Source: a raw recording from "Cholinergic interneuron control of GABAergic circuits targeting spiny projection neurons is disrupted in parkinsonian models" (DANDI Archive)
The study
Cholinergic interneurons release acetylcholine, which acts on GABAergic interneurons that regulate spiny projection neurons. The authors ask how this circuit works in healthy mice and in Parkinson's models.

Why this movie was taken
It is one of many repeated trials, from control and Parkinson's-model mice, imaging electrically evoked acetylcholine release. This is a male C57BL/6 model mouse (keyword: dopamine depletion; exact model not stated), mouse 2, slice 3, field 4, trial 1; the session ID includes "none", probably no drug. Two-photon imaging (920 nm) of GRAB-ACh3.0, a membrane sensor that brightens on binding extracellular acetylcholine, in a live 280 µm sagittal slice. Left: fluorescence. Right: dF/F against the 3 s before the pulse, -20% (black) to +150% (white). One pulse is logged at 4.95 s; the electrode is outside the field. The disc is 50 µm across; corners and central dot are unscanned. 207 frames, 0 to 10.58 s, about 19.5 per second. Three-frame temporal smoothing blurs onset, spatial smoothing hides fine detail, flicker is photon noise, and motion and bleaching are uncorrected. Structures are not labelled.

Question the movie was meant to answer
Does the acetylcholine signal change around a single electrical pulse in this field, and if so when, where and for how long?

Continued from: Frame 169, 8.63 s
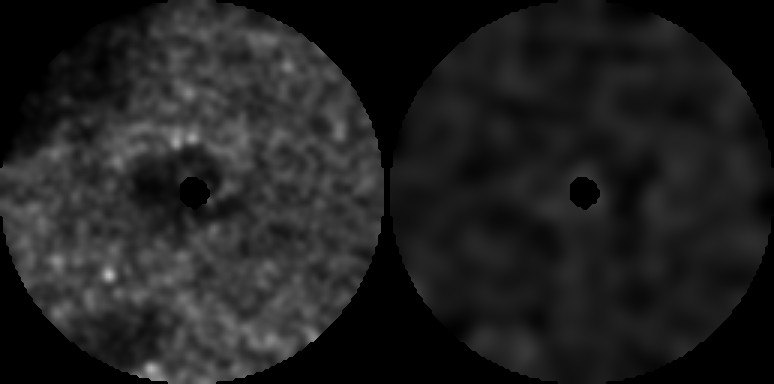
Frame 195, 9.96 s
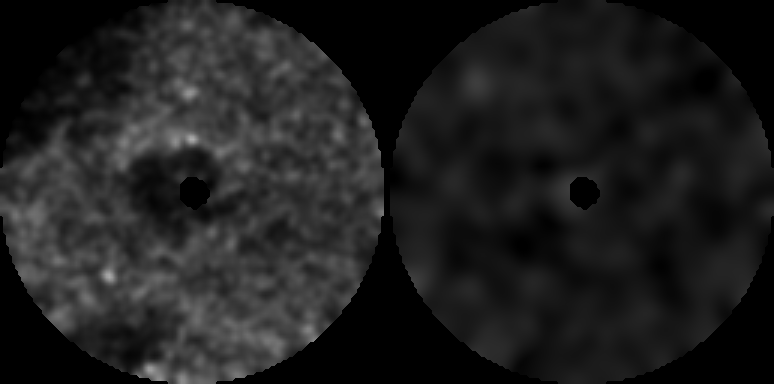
Acetylcholine remains at rest from 8.63 to 9.96 s, now about five seconds after the pulse, with no late release wave. Mean neuropil fluorescence sits about 4–5% below its pre-pulse level, falling only slightly through the interval. This small, smooth loss resembles that in other fields, including a control, and is more likely bleaching than a fall in acetylcholine.

The faint patches at 9.50 and 9.96 s fall in or beside the large dim edge area, where low baseline fluorescence magnifies photon noise in dF/F. They neither persist nor spread like release. The site beside the presumed soma that brightened near 6.16 s still shows no comparable repeat, and the tissue is back in its original position.

The cholinergic axons thus gave one field-wide response that rose and mostly cleared within about a second. Return to rest does not by itself mean that they have recovered. In other striatal slices, single cholinergic interneurons driven every 5 s released acetylcholine reliably each time (PMC10611775), so substantial recovery by now is plausible, but only a second pulse could test that here.

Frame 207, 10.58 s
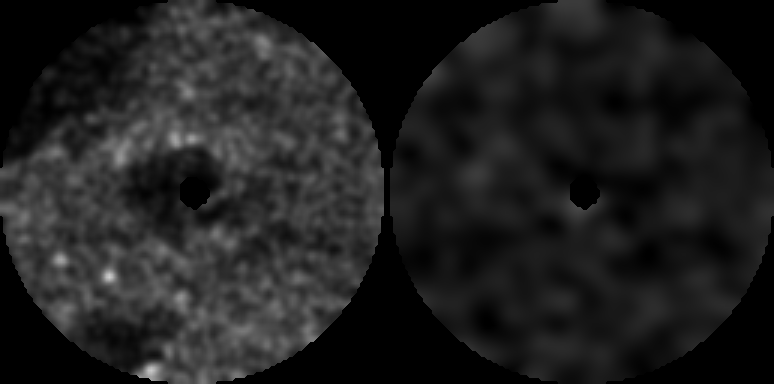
Acetylcholine stays at rest to the end of the recording, about 5.6 s after the pulse, with no late release. Raw neuropil fluorescence holds steady through this interval at about 4–5% below its pre-pulse level; over the whole recording it has lost about nine percentage points, most simply by bleaching. The weak patches beside the unscanned centre at 10.17, 10.48 and 10.58 s are no larger than earlier flicker. The site that brightened near 6.16 s shows no comparable repeat, so that event remains unexplained. The coarser mottling at 10.58 s probably reflects less temporal averaging at the last frame.

The pulse thus evoked one neuropil-wide acetylcholine response, peaking near 5.0 s, halving in roughly 0.2 s and returning to rest within two seconds. A synchronous cholinergic volley, diffusion, enzymatic clearance and slower sensor unbinding probably explain most of this course, while a passing tissue shift shaped the contrast around the presumed soma. Whether release or clearance is altered in this Parkinson's-model tissue needs matched control slices, and the GABAergic response downstream was not measured.

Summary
Cholinergic interneurons supply striatal neuropil through densely branched axons; diffusion and acetylcholinesterase keep the acetylcholine they release brief. Before the pulse, GRAB-ACh3.0 showed no coordinated release; undetected tonic firing remains possible.

The pulse logged at 4.95 s evoked one neuropil-wide rise, probably a near-synchronous volley from many varicosities. The sensor signal climbed steeply at 4.93 s and peaked at about 4.98 s in the inner neuropil and 5.03 s toward the rim, mostly at 75–125% above baseline. At the same moment the whole tissue slid by nearly 0.9 µm, then crept back over about three seconds. Correcting for this leaves the neuropil response unchanged, but removes most of the apparent contrast around the presumed spiny projection neuron soma.

The signal halved in about 0.2 s, reached roughly 5–20% by 5.70 s and met its pre-pulse level by 6.6–6.8 s. Diffusion, enzymatic breakdown and sensor unbinding probably shaped this decay. One small site brightened near 6.16 s, but no field-wide second wave followed. Neuropil fluorescence fell by about nine percentage points from start to end, much as in other fields, so it is probably bleaching.

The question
Yes: the movie clearly shows one acetylcholine response at the pulse. It appears at 4.88–4.93 s, slightly before the logged time because smoothing borrows from later frames. By 4.98–5.03 s it fills nearly all the neuropil; the presumed soma and large dim edge areas gain much less fluorescence. Frames from 5.08 to 5.70 s show the decay, and rest returns by about 6.6–6.8 s.

Finer timing is answered only partly. Smoothing blurs onset, and sensor unbinding probably makes the signal outlast free acetylcholine. The rim's lag recurs in other fields, including a control, so it probably comes from scan order. One trial cannot show whether the disease model alters release or clearance.

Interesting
1. The tissue moved with the pulse, by nearly 0.9 µm here but only 0.1–0.3 µm in three other fields, one of them a control. The shift produced most of the bright streak and dark edge around the presumed soma, so neither should be read as clustered varicosities or a silent border. Confidence is high for the shift, low for its cause; an abrupt mechanical push is one guess. Repeating the pulse with release blocked by tetrodotoxin would separate mechanical from activity-driven movement.

2. A site about 7 µm wide beside the soma brightened again near 6.16 s, rising in about 0.1 s and fading over about 0.3 s. It survives correction for the sideways shift, standing some 40 points above its neighbours, so a brief release from a few varicosities is possible. Movement in depth is not excluded. Confidence is fairly high that the brightening is real, low to moderate for release. Longer volumetric recordings with and without tetrodotoxin would test it.

3. No rebound or large sustained dip was detected after the pulse. Autoreceptors may restrain further release, or resting acetylcholine may be too low for a pause to show; a dip of a few per cent could hide in the bleaching. Confidence is fairly high for no large rebound, low for the cause. Paired pulses, cholinergic cell recordings and an autoreceptor blocker that spares this muscarinic-receptor-based sensor would help.

